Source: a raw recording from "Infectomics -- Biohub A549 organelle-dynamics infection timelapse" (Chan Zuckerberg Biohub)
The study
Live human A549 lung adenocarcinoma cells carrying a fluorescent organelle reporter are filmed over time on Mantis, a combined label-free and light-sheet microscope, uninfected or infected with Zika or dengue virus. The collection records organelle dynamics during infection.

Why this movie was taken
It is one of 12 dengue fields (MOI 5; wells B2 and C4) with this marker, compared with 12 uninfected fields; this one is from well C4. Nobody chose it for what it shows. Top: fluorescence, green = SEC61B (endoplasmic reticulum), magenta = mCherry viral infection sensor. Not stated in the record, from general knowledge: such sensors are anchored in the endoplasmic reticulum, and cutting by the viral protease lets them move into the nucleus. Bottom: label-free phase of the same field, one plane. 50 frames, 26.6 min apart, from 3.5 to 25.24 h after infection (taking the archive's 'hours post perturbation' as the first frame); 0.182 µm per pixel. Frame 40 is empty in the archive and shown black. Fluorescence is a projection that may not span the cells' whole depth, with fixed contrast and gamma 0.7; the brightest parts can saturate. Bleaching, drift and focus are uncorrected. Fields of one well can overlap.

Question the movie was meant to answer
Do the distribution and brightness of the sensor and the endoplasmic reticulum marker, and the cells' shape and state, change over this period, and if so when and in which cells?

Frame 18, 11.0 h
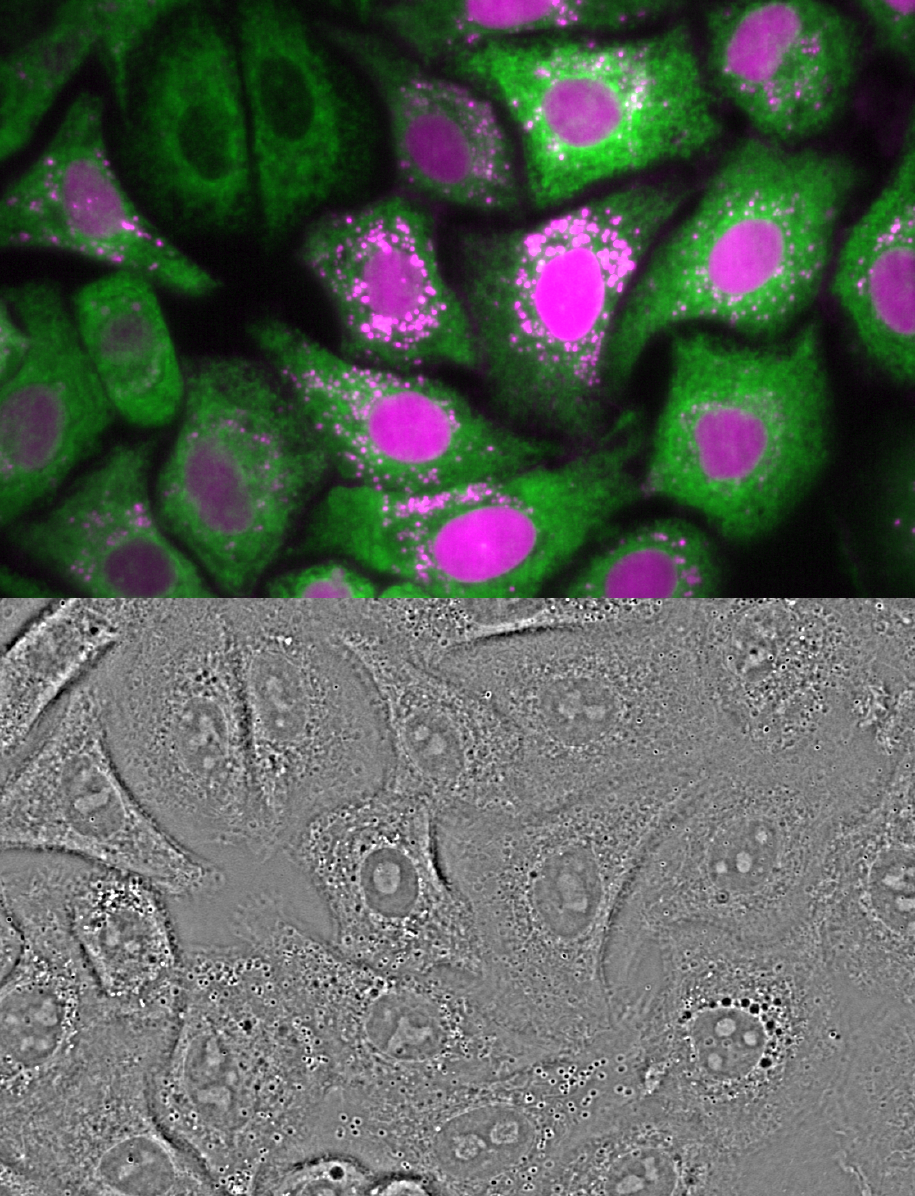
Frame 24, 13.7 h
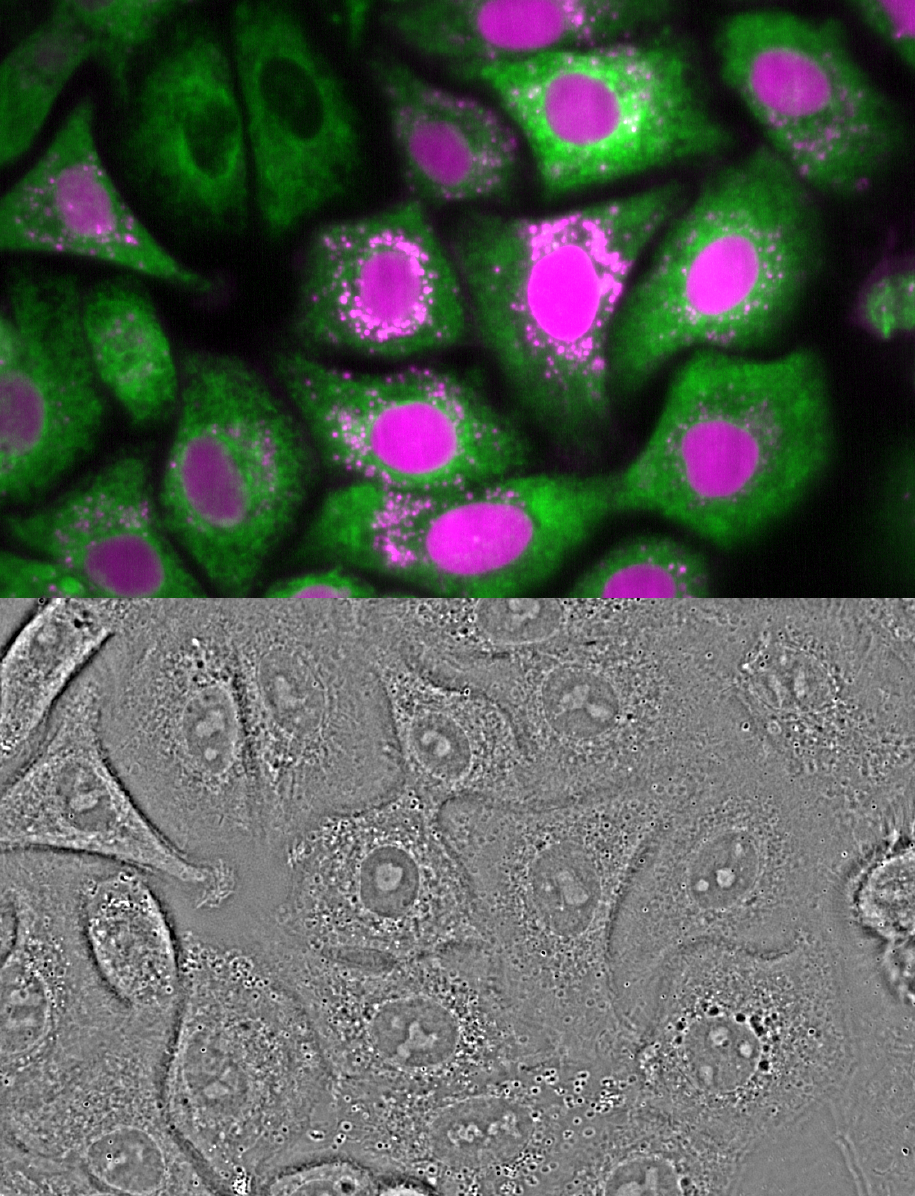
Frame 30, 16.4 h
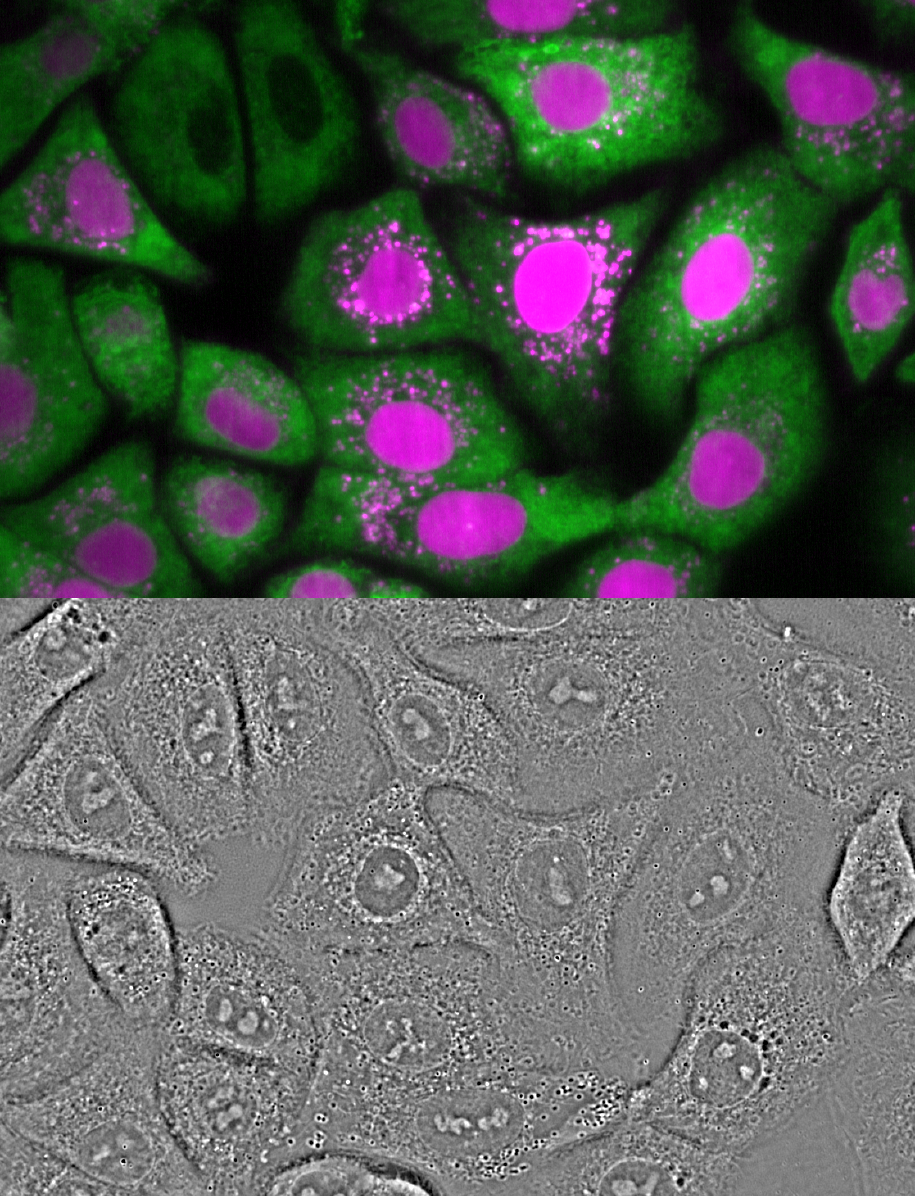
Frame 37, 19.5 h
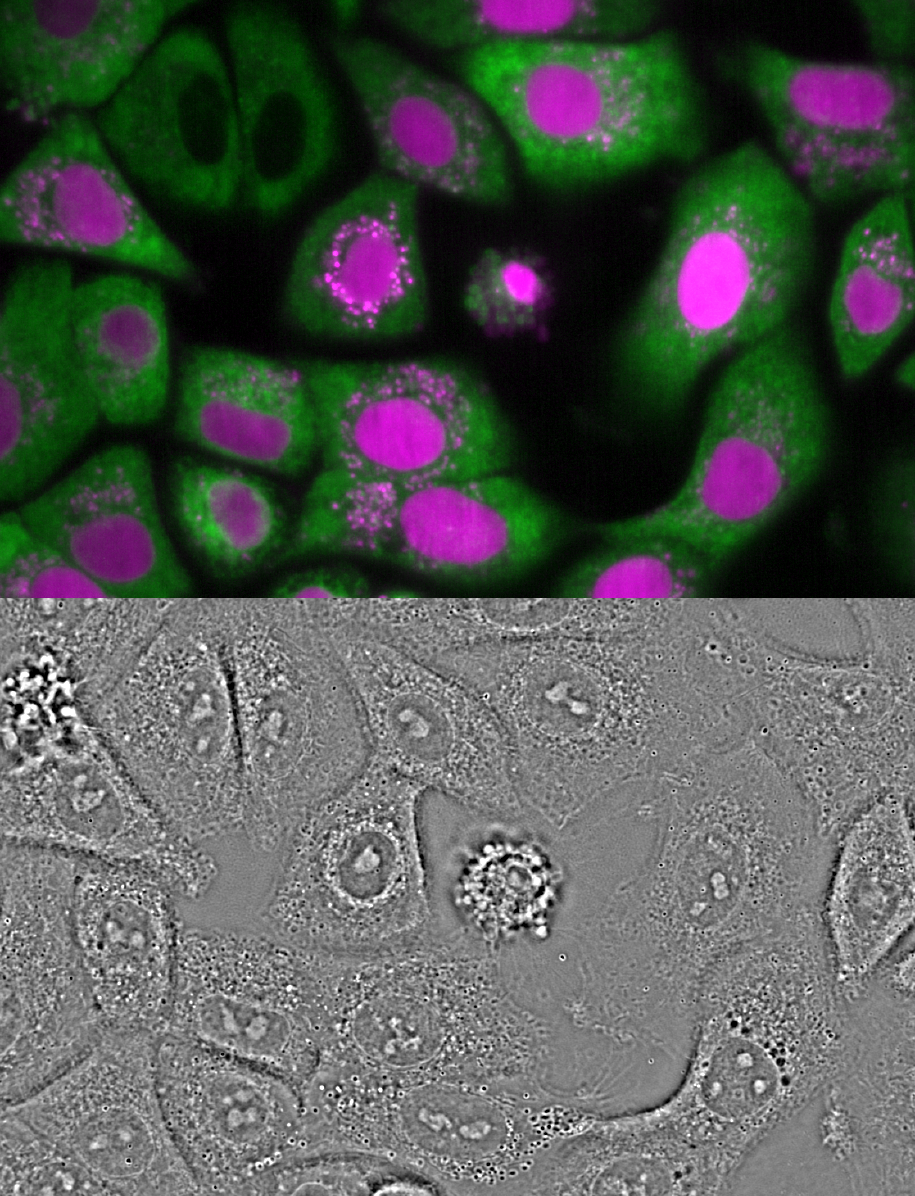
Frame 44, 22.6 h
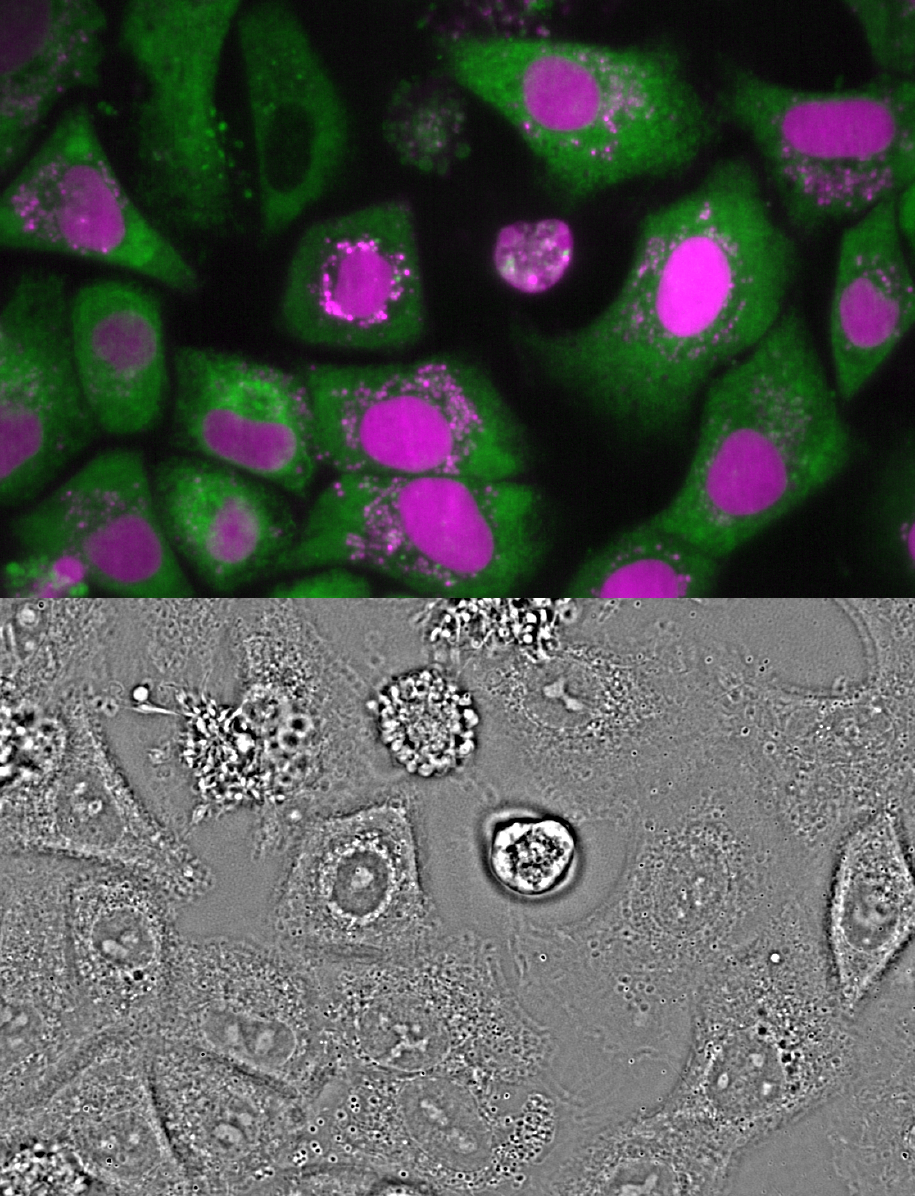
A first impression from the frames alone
Death does not follow the amount of nuclear sensor. Seen: both members of the sensor-poor pair keep dark nuclei and die (by about 19.9 h and 23.9 h), and an upper-left cell with modest signal is dead by 17.7 h. The right-hand neighbour has a saturated nucleus from about 15 h and is still spread at 25.2 h. The central cell, first to fill its nucleus, also dies. Inference: either sensor level mainly reports reporter expression, or some deaths are bystander deaths driven by secreted signals, or survival is set by something other than protease load. This matters because the sensor could be misread as a predictor of cell fate.

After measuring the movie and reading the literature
Sensor brightness did not foretell which cells died
In three fields of one dengue-infected well, 21 of 52 tracked cells with the infection sensor died by 25 h, and the amount of sensor in the nucleus at 11-14 h did not forecast which ones; five dark-nucleus cells that also died had almost no sensor from the start, so their darkness says nothing about infection.

Dengue protease cuts an ER-tethered red sensor, whose red part then collects in the nucleus. The first reader saw dark-nucleus cells die while a brightly filled cell lived. The events are real: the left pair member is dead by 19.9 h, the right by 23.9 h, the upper-left cell by 17.7 h and the bright central cell by 19.5 h; the right neighbour and compact cell remain spread at 25.2 h.

Their cause is untested: there is no stain for virus or caspase, no second sensor-positive dengue well, nothing after 25 h, and I scored deaths unblinded.

The pair is no evidence about protease. Its red is like that of well B2, whose cells lack the sensor, and about a fifteenth of the field average; it never rises. Faint specks leave a trace of sensor possible. A cell without reporter stays dark whether infected or not. Sensor-free B2 cells given dengue also bleb and die. So the pair may be infected cells the sensor could not see; that is inference. The upper-left cell is merely dim, and its nucleus filled before death.

I hand-tracked three fields of the well. Of 52 sensor-positive paths, 21 died. Pooled, nuclear level, normalised level and onset did not separate dying from surviving cells (AUC 0.45-0.52, intervals about 0.3-0.7). Nuclear level did follow initial expression (rho 0.64-0.71), and a likely sister pair with similar nuclei split in fate.

Several measurements disagree. In C4_000000 the three dying cells filled earlier (p=0.04); in the main field normalised level tracked later death in five cells; the field with 12 deaths repeats neither. One sensor-bright cell seems never to fill and survives. All five sensor-negative cells died (p=0.016), but from 3-4 lineages noticed beforehand. Neighbours shared fate in one field of three. Power is 37% for a modest relation (AUC 0.64).

The projection cannot have made the deaths, which are read in phase. It can flatten a true relation: it mixes cytoplasm into nuclear readings, may miss depth, and clips the brightest nuclei; fields are cropped and the movie ends at 25 h.

The record has no fate analysis. The nearest paper, PMC5850402, found that Zika-infected A549 cells die after translocation and untranslocated ones rarely do, in reporter-positive clones. What is left is a level-against-fate test in dengue with a weak null, and a caution: exclude reporter-negative cells and do not read brightness as prognosis.

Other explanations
WEAK REAL RELATION hidden by numbers, censoring or noisy normalisation: about 35%, compatible with the main reading. For: interval upper ends reach 0.61-0.70; C4_000000 onset p=0.04. Against: all pooled estimates lie within 0.06 of 0.5; the field with most deaths shows none.

BYSTANDER DEATH by secreted signals, for the sensor-negative cells: about 20%, untested. For: neighbours share fate in the main field (0.68 against 0.49, p=0.016), weaker in C4_000000 (0.62, p=0.08). Against: none in C4_002001, which has 12 deaths (0.46, p=0.64); sisters inflate the figure; PMC5850402 saw little bystander death with Zika in A549.

SENSOR PROTECTS, or reporter-negative cells are a fragile clone: about 12%. For: 5/5 against 21/52, p=0.016. Against: only 3-4 lineages, noticed before testing; B2 fields retain many live sensor-free cells.

PROJECTION, CLIPPING OR FOCUS: under 5% for the deaths (read in single-plane phase); about 15% that they flattened a true relation.

PHOTOTOXICITY as the main killer: about 5%; no obvious death in one uninfected field.

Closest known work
NEAREST: PMC5850402 (opened, passages read). A549 with an ER-tethered NLS-GFP reporter cut by NS2B-NS3, filmed with Zika at MOI 10. Same: cell line, reporter principle, fate read in label-free images. It reports more than 50% of cells dead within 16 h of translocation, about 80% by 40 h, under 10% of untranslocated cells, and concludes death is cell-autonomous. Differs: Zika not dengue; reporter-positive clones, so a dark nucleus means uninfected there but means no reporter here; the passages read treat translocation as present or absent and do not test level or onset against death time. LEFT AS NEW: only that test, in 52 sensor-positive dengue paths of one well, with a null result of limited power.

PMC9640912 (opened; passages, Results and Discussion read). FlavER in U2OS with dengue, MOI 10: translocation from about 8 h, half-maximum about 14 h, normalised to ER signal. Similar kinetics; the parts read do not test fate.

Not opened, search openings only: PMC4823927 (dengue-2 autophagy and ER stress protect infected cells); PMC5826272 (extreme single-cell heterogeneity of dengue RNA); PMC7150866 (interferon-dependent bystander apoptosis with another virus).

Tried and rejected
Pair as low-protease cells: not supported, red is like sensor-free wells; trace sensor not excluded.
Normalising by initial sensor to rescue a relation: none pooled. Main field alone gave rho 0.90 and 1.00 with later death, n=5, not repeated in C4_002001 (-0.25, -0.36, n=12).
Onset: C4_000000 alone AUC 0.07, p=0.04, 3 deaths; other fields 0.62 and 0.56. Not claimed, but it counts against the null.
Spatial clustering as bystander evidence: below p=0.05 in one of three fields, not claimed.
SEC61B fading as an infection sign: sensor-negative ratios 0.64-0.82, about the sensor-positive 10-90% range 0.42-0.80; bleaching uncorrected, uninformative.
Not done: blinded scoring, counted death rates in B2 and B4, other B4 fields. No tool calls remain.

